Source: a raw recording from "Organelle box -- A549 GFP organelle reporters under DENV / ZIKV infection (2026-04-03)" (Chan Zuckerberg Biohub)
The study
Live A549 human lung adenocarcinoma cells, each well carrying one GFP-tagged organelle marker, were imaged in 3D every 6 h on a spinning-disk confocal under dengue infection, Zika infection or no infection (two control wells).

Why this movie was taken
It is one of 9 fields filmed with this marker in the dengue well (C2), part of a systematic collection across markers and conditions; it was not chosen for what it shows and may be uneventful. Left panel: GFP-tagged NCLN, an endoplasmic reticulum marker, as a maximum projection that may not span the cells' whole depth, shown with gamma 0.7 and fixed contrast; the brightest parts can saturate. Right panel: label-free phase, one plane, same field. Scale 0.352 µm per pixel. There are 4 frames, at 0, 6, 12 and 18 h after the first; filming began a few hours after virus was added, exact time and dose not given. No channel reports which cells are infected. Cells can move, divide or detach unseen between frames. Bleaching, drift and focus are uncorrected. Fields of one well may overlap and are not independent replicates.

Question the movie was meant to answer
Do the distribution and brightness of the NCLN reporter, and the shape and number of cells, change over 18 h in the dengue-exposed well, and how does this compare with the Zika and uninfected wells?

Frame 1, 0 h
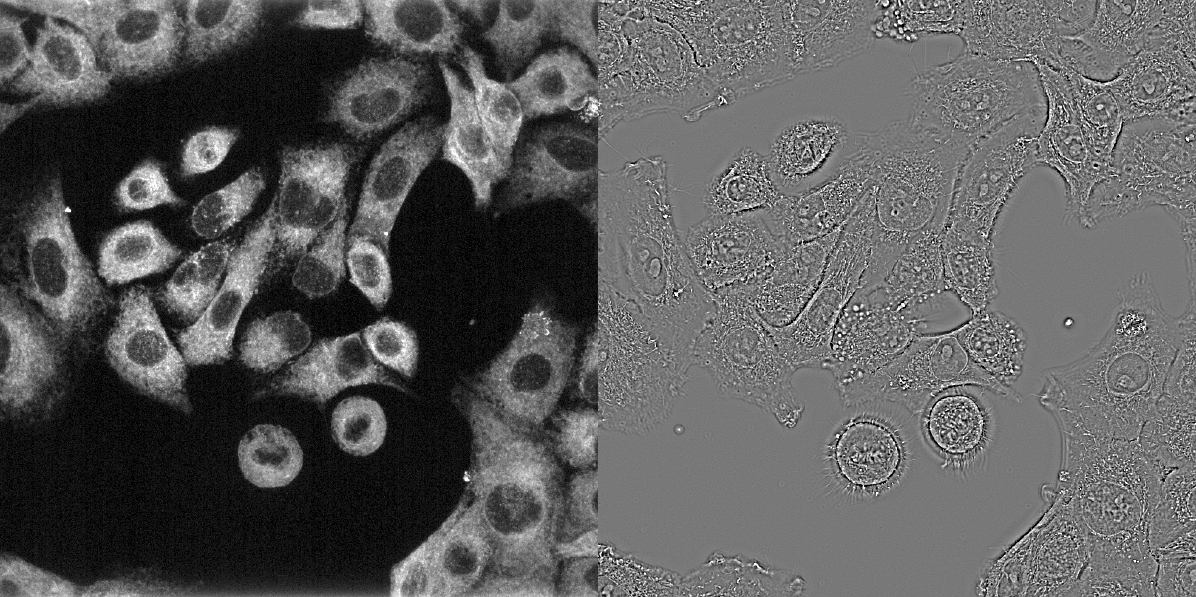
These A549 lung epithelial cells carry GFP-tagged NCLN (nicalin), a membrane protein of the endoplasmic reticulum. From other work, nicalin belongs with NOMO and TMEM147 to a complex that joins the Sec61 translocon when ribosomes insert multi-spanning membrane proteins. Dengue depends on this compartment: its polyprotein is made and threaded through ER membrane, its RNA is copied in ER invaginations, and new particles bud into the lumen. The experiment asks whether that takeover redistributes or changes the amount of the reporter, and whether cells later round up, detach or die.

At this first time point, a few hours after virus was added, the ER looks broadly ordinary. NCLN fills the cytoplasm as a fine mesh, densest around nuclei and thinning toward the spread edges, and outlines some nuclei, as expected because the outer nuclear membrane is continuous with the ER. Compact cells look brighter than flat ones, probably partly because they are thicker. Several cells in the central island have off-centre nuclei and small bright puncta, of unknown cause. Two round cells, held by radiating retraction fibres, exclude NCLN from a central, irregular zone, consistent with mitotic chromosomes rather than death. The epithelium is subconfluent and mostly well attached; which cells are infected cannot be told.

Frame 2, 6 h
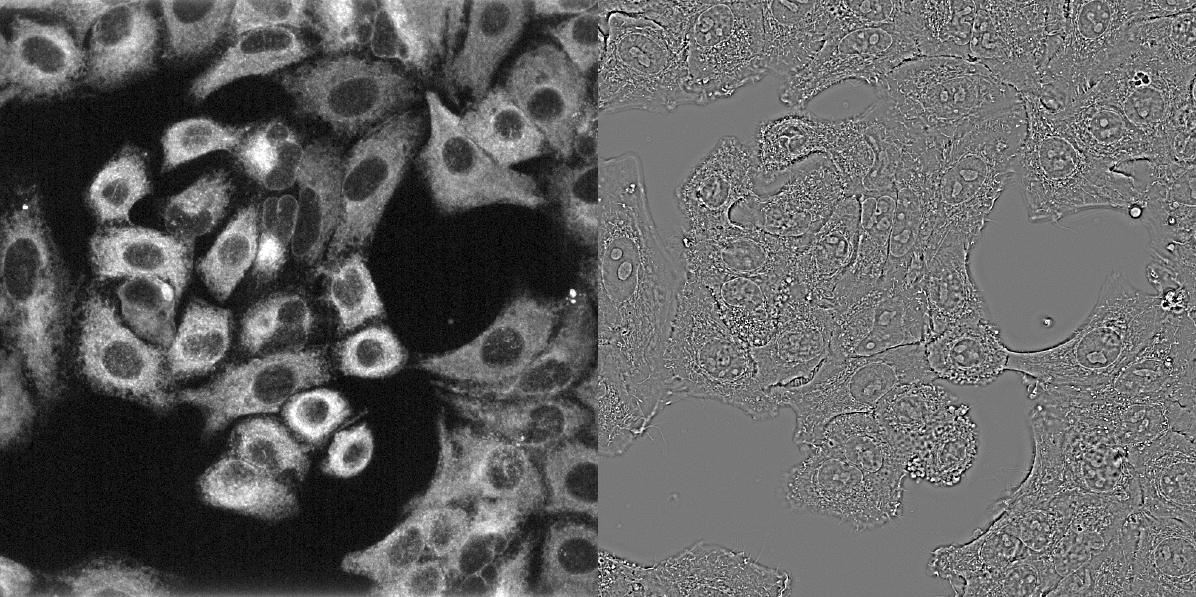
A few cells now gather their ER into a dense mass beside the nucleus, while most keep an even mesh. In two cells of the central island, and one at the upper edge, NCLN is very bright on one side of an indented or lobed nucleus, over three times the typical cell signal, with only a thin nuclear-envelope rim elsewhere. This sharpens the off-centre nuclei seen at 0 h. In other work, flaviviruses including dengue concentrate ER beside the nucleus to replicate (PMC10754076), although those large compartments rose from about 16 h after Zika infection, so an infected cell here would be early. Without an infection marker, crowding or reporter-induced ER stacking remain alternatives. Lobed nuclei and milder one-sided ER also occur in the uninfected wells, so neither identifies infection. Brightness could reflect packing rather than more NCLN.

Both rounded cells are gone, and four attached cells lie nearby, probably two daughter pairs, which supports mitosis. The island has filled in, and its lower corner now touches the right-hand sheet. One wedged cell has smooth, meshless signal and a bright nodule, of unknown cause. There is no widespread rounding or loss.

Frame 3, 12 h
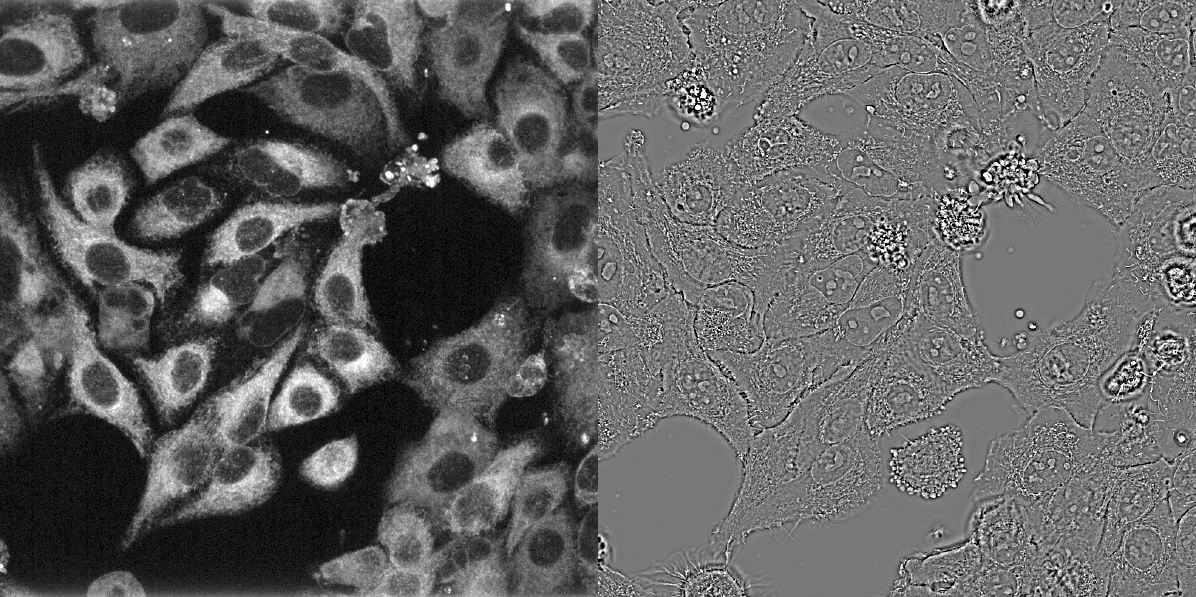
Cell death has now become obvious in the epithelium while most cells stay attached and keep spreading. About seven shrunken, granular or blebbed bodies sit on or between cells in phase, over and beside the island, along the right-hand sheet and at the upper left; none this prominent was present at 6 h. In some, NCLN is broken into bright beads and fragments, so the ER has collapsed with the cell; one granular body over the island carries little signal. This looks like apoptosis, but some bodies may have drifted in. At this time three uninfected fields show no more than one comparable body each, so imaging alone is a weaker explanation; dengue is possible, with local crowding and reporter load still open.

One-sided ER packing persists without spreading to most cells. One island cell keeps a dense NCLN mass against its nucleus, and a neighbour has smooth, meshless signal beside a displaced nucleus. At the island's top, a cell with a similarly lobed nucleus has its ER in a broader crescent, so the packing there may have loosened. The wedged cell with smooth ER survives but has lost its bright nodule; the dark spaces in it are partly lobes of its nucleus, with smaller ones that could be vacuoles. This state is not quickly lethal.

Island cells have elongated along the left-hand cells, which their thin margins already touched. A compact cell below has a beaded margin, possibly blebbing, while a round cell at the lower edge has retraction fibres and may be dividing.

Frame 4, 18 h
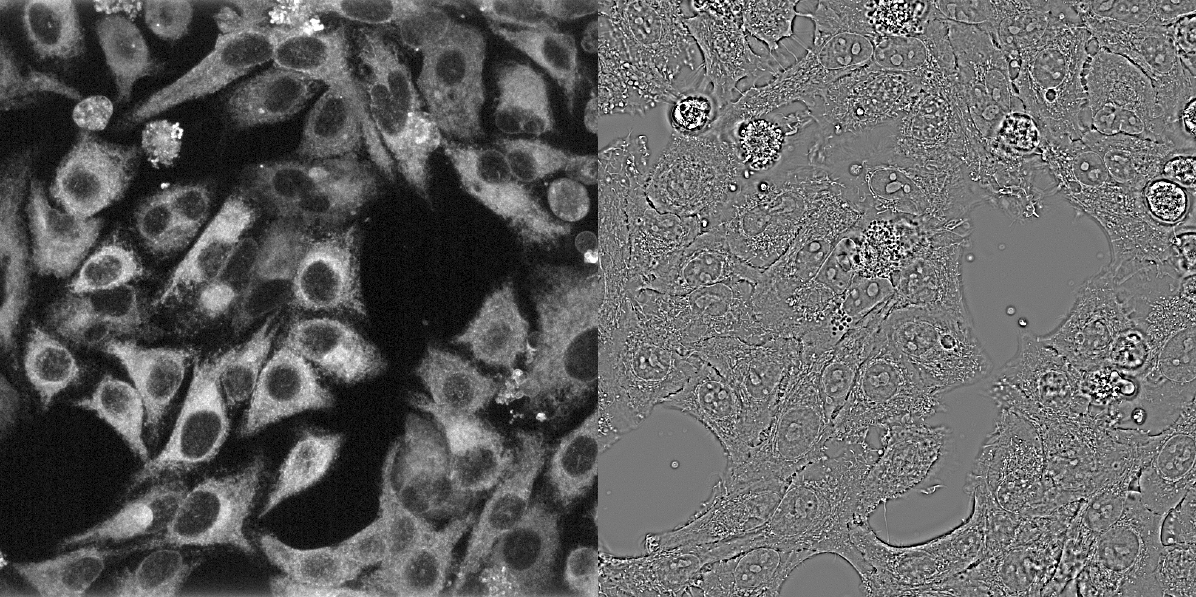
One-sided ER packing is persisting and appearing in new places, yet most cells still keep an even NCLN mesh. The dense mass in the central island has rounded into a sharply bounded, inclusion-like body, smaller and about a quarter dimmer than at 12 h, so it has condensed without gaining signal. The smooth-ER cell beside it has also dimmed by about 30%, while typical cell signal barely changed; its nucleus stays displaced. At the island's top, a cell with a lobed nucleus is now dim apart from a small bright nodule, perhaps the packed cell seen there earlier. Below, a cell has a bright, round-edged mass pressed against its nucleus, not evident there at 12 h. Stacked or whorled ER could look like this. Dengue replication membranes are possible, but reporter-driven stacking would also fit.

Death continues without clearing the sheet: about eight refractile, rounded or granular areas lie among attached cells, some with bright NCLN clumps, while one round body on the right keeps even NCLN and may still be intact. The dark granules by the smooth-ER cells lie where a granular body lay at 12 h and now cover a larger area; they could be its remains, engulfed debris, or vacuoles.

The compact cell with a beaded margin has spread and elongated, so it was not dying. Two flat cells lie where the round lower-edge cell was, consistent with division. Growth and loss therefore coexist. Three uninfected fields have at most two comparable refractile bodies each at this time, while a second dengue field has several, so loss is greater in these dengue fields, though dengue's role in any single cell is unproven.

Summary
Nicalin sits in the ER membrane, so the reporter shows how A549 cells arrange the compartment where dengue makes its proteins, copies its RNA and assembles particles. At 0 h, most cells had an ordinary mesh, densest around the nucleus, and two rounded cells looked mitotic. By 6 h, four attached cells lay nearby, consistent with division, while a few cells had packed their ER against one side of an indented or lobed nucleus. At 12 h, about seven shrunken, granular bodies appeared, some with fragmented NCLN, suggesting apoptosis. At 18 h, a dense mass in the central island had become smaller, rounded and sharply bounded, and a similar one had appeared in a lower cell. Dead or dying bodies remained, yet most cells kept an even mesh, and the epithelium spread and closed gaps. The population therefore diverged: a minority reorganised its ER or died while the rest grew. Infection is a possible cause, but no marker links it to these cells.

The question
NCLN distribution changes in a minority of cells, with one-sided packing from 6 h and rounded masses clearest at 18 h. Typical cell signal falls by about 13% over 18 h. In the other fields checked, mean signal falls by a similar or larger amount: about 13% in a second dengue field, 20% in a Zika field and 15–25% in three uninfected fields. The dimming is therefore probably bleaching or spreading, and gives no evidence of a dengue-specific change in NCLN. Dense packing recurs in the second dengue field at 12 and 18 h, and one Zika cell develops a rounded NCLN body beside its nucleus by 12–18 h. In the uninfected fields, lobed or displaced nuclei and mild one-sided ER occur, but I saw no comparable rounded mass in a well-spread cell. Very bright NCLN clumps did form in a rounded uninfected cell, so dense reporter alone is not proof of virus. Strongly refractile areas, mostly dead or dying cells, number none, none, seven and eight here and none, none, two and six in the second dengue field. Uninfected fields never exceed three and hold one or two each at 18 h; the Zika field shows a clear fragmented cell at 18 h, with dividing or rough-surfaced cells confusing the count. Attached cells probably increase here, as the sheet's cover in phase rises from about 72% to 91%, although migration and unseen losses prevent a firm count. Three uninfected fields and one Zika field from single wells support a difference in packing and death, not proof that dengue causes it.

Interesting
1. Dense NCLN masses lie against displaced or indented nuclei (6–18 h). They could be stacked ER, from reporter load, or replication membranes: dengue and Zika concentrate ER beside the nucleus in other cells (PMC10754076), and perinuclear ER signal rises during dengue infection (PMC9640912). I am confident of the packing but not its cause. Correlative electron microscopy with dsRNA or NS3 staining, compared with uninfected cells of matched reporter level, would separate these.

2. Several cells have lobed or apparently multiple nuclei, clear at 6 h and again at 18 h. ER masses may deform nuclei, or division may have failed; overlapping cells could mimic this. Uninfected cells also show such nuclei, so the virus is not required. Confidence is moderate. A DNA and membrane label filmed every few minutes would distinguish the causes.

3. Dark granules in the island at 18 h lie where a granular body with little NCLN lay at 12 h, and cover a larger area. Neighbours may be engulfing a dying cell, or a stressed cell may be filling with vacuoles. Confidence is low. Adding labelled apoptotic cells and a lysosomal dye, with and without phagocytosis inhibitors, would test engulfment.

